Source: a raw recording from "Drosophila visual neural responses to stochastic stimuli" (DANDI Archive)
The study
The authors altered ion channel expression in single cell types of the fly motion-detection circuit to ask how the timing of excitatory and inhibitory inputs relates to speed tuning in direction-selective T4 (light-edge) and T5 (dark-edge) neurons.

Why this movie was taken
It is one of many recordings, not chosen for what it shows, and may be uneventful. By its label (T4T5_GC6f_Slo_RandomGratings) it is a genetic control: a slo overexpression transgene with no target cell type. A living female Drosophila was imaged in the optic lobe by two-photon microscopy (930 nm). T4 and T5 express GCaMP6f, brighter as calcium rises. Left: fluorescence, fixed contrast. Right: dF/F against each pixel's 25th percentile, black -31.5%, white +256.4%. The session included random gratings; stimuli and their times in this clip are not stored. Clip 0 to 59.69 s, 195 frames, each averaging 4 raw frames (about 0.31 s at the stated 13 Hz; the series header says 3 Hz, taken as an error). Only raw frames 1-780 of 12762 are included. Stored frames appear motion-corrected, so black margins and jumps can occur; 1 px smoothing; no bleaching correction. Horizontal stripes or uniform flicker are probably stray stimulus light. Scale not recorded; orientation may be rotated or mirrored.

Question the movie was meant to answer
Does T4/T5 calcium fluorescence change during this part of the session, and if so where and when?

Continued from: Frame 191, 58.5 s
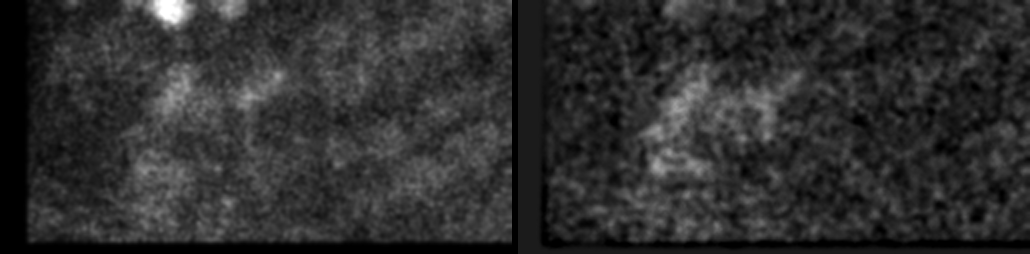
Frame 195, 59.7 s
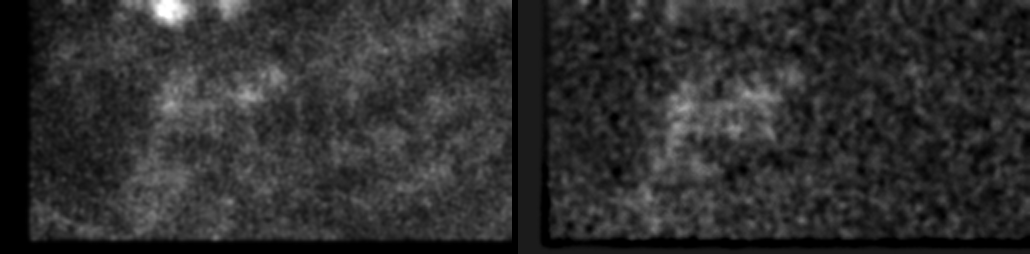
T4/T5 neurites below the compact structure hold a weak, partly fading calcium signal to the end of the clip, without developing into a full response. The strip and the short lower bar are strongest at 58.8 s and then lose about a third of their dF/F by 59.7 s. The branch dips before becoming clearer at 59.7 s, in raw fluorescence too. Weak continuing input that roughly balances clearance could sustain such a signal, since the lower-edge and strand bursts collapsed within about a second.

The near-margin streak also becomes clearer from 58.8 s as the tissue keeps shifting, so a depth change may account for part of this low plateau. A small spot across the neuropil, present only at 58.8 and 59.1 s, coincides with sharpening of a band there and is probably movement.

Overall, T4/T5 calcium rose briefly at 0.3 s and then clearly in three bouts, beginning near 8, 23 and 46 s; this last rise is weaker and less certain.

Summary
T4 and T5 neurons detect the direction of visual motion. In other work, their dendrites compare inputs with different delays, and effective motion depolarises them and opens calcium channels, which GCaMP6f reports. Here the oblique band responded briefly at 0.3 s, then the cells rested until 7.7 s. A first bout started near 8 s in the oblique band and passed to clusters below the compact bright structure. At 11.4-12.9 s a wave crossed from the near margin through the hook-shaped group and beyond, and the hook decayed until about 16 s. A second bout began at 23.4 s with a wave in the same direction, ending at the lower tissue edge at 24.6-24.9 s. After weak activity near 28-30 s, a wave ran the opposite way, toward the near margin, at 34.2-35.4 s and cleared by 38.8 s. A third bout, at 46.5-47.7 s, again ran toward the near margin. A few small groups were weakly active at 50-54.5 s, and a modest rise lasted from 56.9 s to the end. The waves suggest that excitation reached neighbouring cells one after another.

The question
Largely answered. T4/T5 fluorescence clearly changes at 0.3 s and in three bouts (about 8-16, 23-39 and 46-48 s), mostly in neurites below the compact structure, plus the oblique band (0.3, 8.3 s) and the lower tissue edge (12.3-12.9, 24.6 s). Tissue landmarks shift far less than the activity travels, so movement does not make the waves. Changes near 4.9, 7.7, 17.5, 31 and 40 s are probably movement, and the rise after 56.9 s may be partly so. Five other control flies recorded the same way show bouts at nearly the same times (about 12, 24, 34, 47 s and usually 58 s). This clip's activity matches each of them better at near-zero lag than at almost all other lags. A shared visual stimulus is therefore the likely cause, although its form and times are not stored. The clip cannot say which layers or subtypes responded, or whether this control differs from other genotypes.

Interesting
1. Waves cross the neuropil in about 1.5 s, away from the near margin at 11.4-12.9 and 23.4-24.9 s and toward it at 34.2-35.4 and 46.5-47.7 s. At least two other control flies show the same two directions in the same order. A single edge sweeping over a retinotopic map, then reversing, would do this; a grating of many bars should light several places at once. The waves are certain, the edge a guess. Test: align activity to the stimulus record and map receptive fields.

2. The hook is driven by waves in both directions, in nearly the same shape (12.0 and 35.1 s), whereas the lower-edge lobes appear only with the first direction and the ring and lobes of 46.5-46.8 s only with the other. Some of these groups may prefer one direction, and the hook may mix several subtypes. Moderately sure of the pattern, less of the cause. Test: directional tuning of each group over repeats.

3. The hook faded with a time constant of 1-1.5 s in both bouts, whereas the lower-edge lobes, the paired spots and the strand fell with about 0.4 s. Calcium load or lingering input may differ. Moderate confidence: the falls recur while landmarks hold still, but sampling is only every 0.3 s. Test: faster volumetric imaging with voltage and calcium indicators.

